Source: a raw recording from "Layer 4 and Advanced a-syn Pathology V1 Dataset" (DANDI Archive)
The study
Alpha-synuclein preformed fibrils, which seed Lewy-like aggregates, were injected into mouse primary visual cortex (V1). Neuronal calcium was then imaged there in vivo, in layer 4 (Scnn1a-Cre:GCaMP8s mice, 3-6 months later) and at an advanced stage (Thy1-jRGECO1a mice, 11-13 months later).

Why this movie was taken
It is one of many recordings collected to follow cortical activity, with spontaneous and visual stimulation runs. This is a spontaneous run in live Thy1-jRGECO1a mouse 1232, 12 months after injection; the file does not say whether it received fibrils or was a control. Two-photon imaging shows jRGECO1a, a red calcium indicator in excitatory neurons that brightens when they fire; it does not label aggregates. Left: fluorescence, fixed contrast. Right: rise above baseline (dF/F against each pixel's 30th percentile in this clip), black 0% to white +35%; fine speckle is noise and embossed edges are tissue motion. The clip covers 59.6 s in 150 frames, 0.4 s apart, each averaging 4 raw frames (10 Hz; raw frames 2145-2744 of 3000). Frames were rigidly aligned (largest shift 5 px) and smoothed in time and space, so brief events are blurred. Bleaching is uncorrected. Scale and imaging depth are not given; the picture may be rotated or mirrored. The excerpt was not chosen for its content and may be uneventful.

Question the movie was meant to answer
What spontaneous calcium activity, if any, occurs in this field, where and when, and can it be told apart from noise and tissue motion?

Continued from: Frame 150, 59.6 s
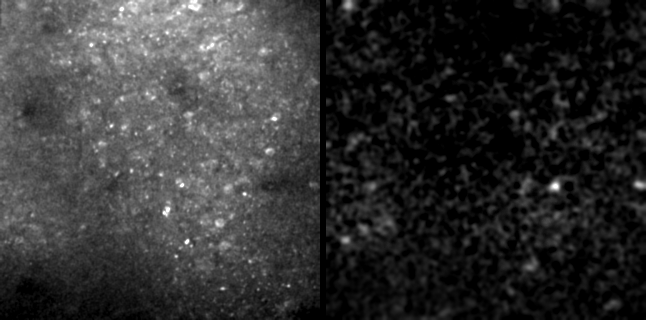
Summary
Excitatory neurons in this V1 field fire sparsely, punctuated by brief local bouts that repeatedly draw on some of the same cells. Spikes admit calcium, jRGECO1a brightens, and clearance then dims each cell in place, often within about a second. With no stimulus, recurrent and thalamic input and arousal presumably set the timing.

Small groups were active around 4.8 to 6.8 s, then mostly different cells at 10.8 to 11.6 s and 12.8 to 14.0 s. Movement obscured activity near 20.4 s. Further bouts came at 27.2 to 28.0 s and, probably, 31.2 s. The clearest ran from 33.6 to 36.8 s: it re-engaged both somata and other cells of the first bout, in a different order, and ended in a row of somata beside a probable vessel that cleared by 38.0 s. Part of the 13.2 to 14.0 s set returned at 40.4 s. A distant cell fired strongly at 46.4 to 47.2 s as the first bout's oblique chain reappeared weakly. Motion returned near 50.4 s. Vessel-side cells fired at 54.4 to 56.0 s and again at 58.0 to 58.4 s, and one of them restarted at 59.6 s.

Beneath this, the neuropil swung from about 7% below to 7% above baseline, often every few seconds.

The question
Largely answered. Spontaneous calcium activity does occur: brief, mostly local events, clustered most convincingly near the vessel. The row of somata at 36.4 s is the best evidence; several match rounded cells brighter in raw fluorescence and fade in place before the field darkens. Single cells at 24.4 to 25.2 s and 46.4 to 48.0 s also stand apart, and many cells reappear at the same spot many seconds later, which noise would not do.

The field-wide darkenings (14.0, 19.2, 25.6, 32.8, 45.6 and 58.8 s) are not losses of overall brightness. The diffuse signal falls by about 4 to 7% while compact bright puncta keep theirs, and speckle vanishes only because values below baseline are shown as black. Reduced neuropil activity is the likeliest cause, and at 11.2, 27.2 and 33.6 s the neuropil rises in some regions and not others. Neuropil signals coherent over at least 200 micrometres are known from mouse V1 [PMC5519560].

Weak rises and spots abutting bright puncta cannot be separated from motion or refocusing, especially at 20.0 to 21.2 s and 50.0 to 51.6 s. Spike counts, exact firing order and any effect of alpha-synuclein remain unanswered.

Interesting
1. Groups of cells recur. The pattern at about 5 s resembles that at 34.4 to 35.6 s, the 13.2 to 14.0 s set resembles 40.4 s, and 52.0 s resembles 56.0 s, each beyond what randomly time-shifted cells give. The order of recruitment changes, so this looks like a shared-input ensemble rather than a fixed wave; recurring spontaneous ensembles are known in mouse V1 [PMC8376248]. Moderate confidence, because the pairs were picked after seeing the movie. Test by detecting ensembles in one half of the full run and predicting the other, then stimulating one member optogenetically.

2. Neuropil swings are broad but can start locally, as in the patches at 26.4 and 33.2 s and beside one pair of cells at 54.4 and 58.0 s. They could report shared synaptic input or local dendrites; out-of-focus somata may add. The 20.0 s rebound came with movement, so arousal is a candidate. Moderate confidence that they are biological. Test with pupil and running records, multi-plane imaging and a glutamate indicator.

3. Many compact puncta stay bright throughout, including when nearby somata are quiet and the neuropil falls. They could be lysosomal jRGECO1a, reported in Thy1-jRGECO1a mice [PMC6181368], lipofuscin, or cross-cut processes. High confidence that they persist, low on identity. Test with spectral imaging, lysosomal and phospho-synuclein staining of the same tissue, and age-matched control and indicator-free mice.

